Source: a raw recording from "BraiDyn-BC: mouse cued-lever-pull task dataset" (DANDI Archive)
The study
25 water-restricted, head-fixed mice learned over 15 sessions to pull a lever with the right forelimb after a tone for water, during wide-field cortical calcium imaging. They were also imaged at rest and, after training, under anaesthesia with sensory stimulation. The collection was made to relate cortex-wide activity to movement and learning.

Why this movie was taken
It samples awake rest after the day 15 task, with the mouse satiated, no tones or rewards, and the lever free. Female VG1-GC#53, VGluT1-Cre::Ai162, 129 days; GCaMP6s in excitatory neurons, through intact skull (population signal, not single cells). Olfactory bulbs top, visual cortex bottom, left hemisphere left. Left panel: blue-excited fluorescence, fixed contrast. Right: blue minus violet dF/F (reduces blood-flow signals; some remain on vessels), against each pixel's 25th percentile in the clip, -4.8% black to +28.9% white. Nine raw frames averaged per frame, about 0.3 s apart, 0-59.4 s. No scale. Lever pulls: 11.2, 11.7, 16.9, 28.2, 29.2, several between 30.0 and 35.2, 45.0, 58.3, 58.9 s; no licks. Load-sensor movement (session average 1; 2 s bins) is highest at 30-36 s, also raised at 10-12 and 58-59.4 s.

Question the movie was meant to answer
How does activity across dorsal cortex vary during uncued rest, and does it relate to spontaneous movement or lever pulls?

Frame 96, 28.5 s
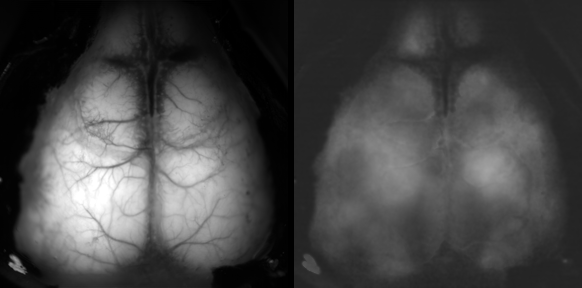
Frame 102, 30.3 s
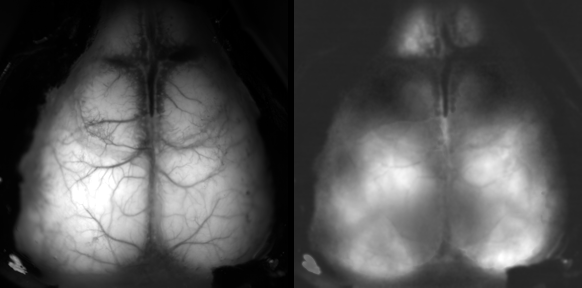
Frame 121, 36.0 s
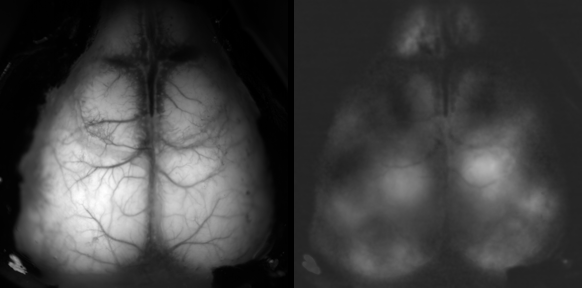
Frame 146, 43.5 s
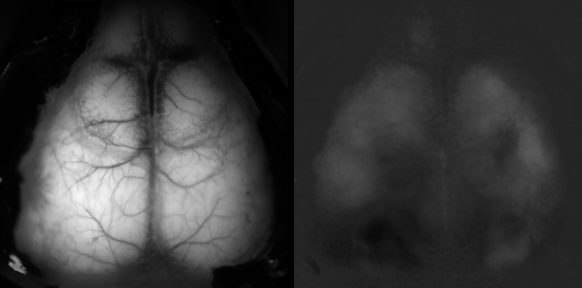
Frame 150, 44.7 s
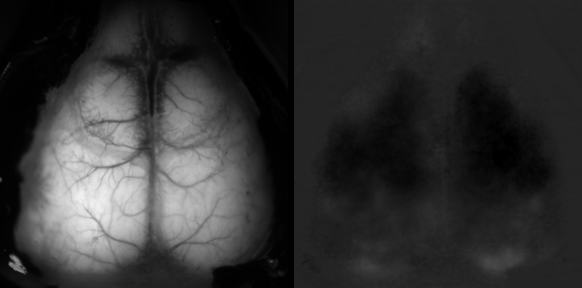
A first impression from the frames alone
Frontal cortex splits during the pulling bout: medial islands stay raised while the anterolateral part stays out. Seen: from 30.3 to 36.0 s a small pair of patches just behind the olfactory bulbs, flanking the midline, stays above the surrounding frontal cortex. The anterolateral frontal cortex beside them stays near its low-activity baseline while somatosensory cortex is strongly active. The notes describe the missing anterolateral response but not the medial pair. Established: in other mouse work, anterolateral frontal cortex is tied to licking and its preparation, while medial secondary motor cortex has broader roles in action. Inference: a satiated mouse pulling without licking may engage only the medial division, so the anterolateral rise in the task may reflect licking or reward expectation more than the pull.

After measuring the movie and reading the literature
Outer frontal cortex quiet in most movement bouts
In one mouse at rest, the outer frontal cortex stopped its usual frequent bursts in 4 of 6 strong movement bouts while a strip beside the midline stayed mildly active, and two of those bouts came before training, with no lever pull or lick; it is not known whether movement or the lack of licking is the cause.

Two tests that the interpretation needs could not be run: pulls with and without licks at matched movement, and what the body was doing (no video). Generality was tested and failed.

Seen. During the movement bout at 30-36 s the frontal cortex divides. A strip on each side of the midline is raised by about 5 %, anterolateral (AL) cortex sits at about 0 %, and limb somatosensory cortex is up by more than 20 %. Medial exceeds AL in 20 of 20 frames and for every ROI placement tried. Raw blue shows the same, the violet change is smaller medially, and the image does not shift. The 'islands' are a shelf joined to posterior activity. Its growth toward the midline and correlation with the sinus mean that some vessel contamination or scatter is likely. The more unusual part is lateral: AL bursts, 19 in the clip, stop.

Count. In this mouse's two rest clips, medial exceeds AL in 6 of 6 strong bouts, and AL is silent in 4 of 6. Two of the four are from day 0, before training, with no pull or lick. Pulling, training and satiety are therefore not required, contrary to the first reader's framing. The same mouse's task clip gives 0 of 7; the other mice give 0 of 3, 0 of 2 and, without a clear movement bout, 1 of 3.

Against this reading. AL does not anticorrelate with hindlimb cortex significantly, only with the bulb. The medial strip follows hindlimb cortex in all six clips, so part of the gap is not special to movement. One no-lick bout (58.5 s) keeps AL active.

Licking. The reader's second idea, that licking raises AL in the task, remains open: AL is quiet in 4 of 5 non-licking rest bouts and raised in all task bouts in or near licking. But AL bursts at rest need no licks (19 of 19), and one licking bout in another mouse has low AL. Three of five no-lick pull clusters have AL of at least 10 %, but so do 38 % of random times, so this settles nothing.

Data handling. Nine-frame averaging cannot create the split. A clip-based baseline sets zero but not the lost fluctuation. A one-minute excerpt of a ten-minute session supplies few bouts, which limits every correlation. Wide-field scatter could inflate the medial strip.

Nearest work is PMC10120783: steady walking is dominated by S1, with anterior M2 distinct. The source text searched does not report the split. What is left as new is AL silence in one mouse on two days; its cause is untested.

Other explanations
1. Licking decides AL (part of the first reader's account). For: in this mouse's rest clips AL is <=2 % in 4 of 5 bouts without licks; the one rest bout with a lick has AL 4.1 %; all 7 task bouts, in or next to lick bouts, have AL 2.1-6.1 %. Against: 19 of 19 AL peaks in this clip occur with no lick, so AL needs no licking; in rec_16131128 a bout containing licks (9.0-11.7 s) has AL only 2.9 %. Task licking, pulling, cue and reward coincide. As a contributor about 35 %, compatible with the best explanation.
2. Pulling itself engages only medial cortex. Against: day-0 bouts have no pull. In 3 of 5 no-lick pull clusters here AL reaches 10-11 %; but AL >=10 % occurs around 38 % of random times, so this is not proof that pulls drive AL. About 10 %.
3. Vessel, brain motion or scattered light raises the medial strip. For: gradient to the midline, sinus correlation, medial-S1 correlation in every clip. Against: small violet change, no frame shift, patch 15-25 px from the sinus. Scatter is not excluded. About 20 % for most of the medial rise; it does not explain lost AL bursts.
4. Baseline or subtraction makes AL look flat. Raw blue agrees. About 5 %.

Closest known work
Nearest, PMC10120783 (opened, passages): wide-field imaging of locomotion. Same: in steady walk the initial cortex-wide activation falls off and S1 is the most active relative to rest; anterior M2 is distinct, mostly in connectivity. Differs: locomotion on a disk; no medial-up/AL-silent split in passages read. Left as new: the silence of AL bursts beside an active medial strip, in one mouse.
PMC10255067 (opened, passages): ALM/RFA units respond to unrewarded pulling and licking, more strongly to licking, some suppressed. Supports lick preference, against lick-only. Differs: spikes, no medial comparison.
PMC8285666 (opened, passages): orofacial suppression beside excited secondary motor cortex; cued licking, transient.
PMC9671502, PMC12871110, PMC11136495: opened, passages; self-initiated pulls, resting forepaw motifs, walking-linked cells; no such split in passages read.

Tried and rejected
Subtraction as the whole cause. Brain shift. ROI placement. Discrete islands. Pull as requirement. Generality: failed. AL rises at no-lick pulls as proof against the lick account: withdrawn, because random times give AL >=10 % in 38 %. Lick v no-lick pulls in the task: not usable, no-lick pulls are brief and abut lick bouts (AL 2.9 v 4.4 %).

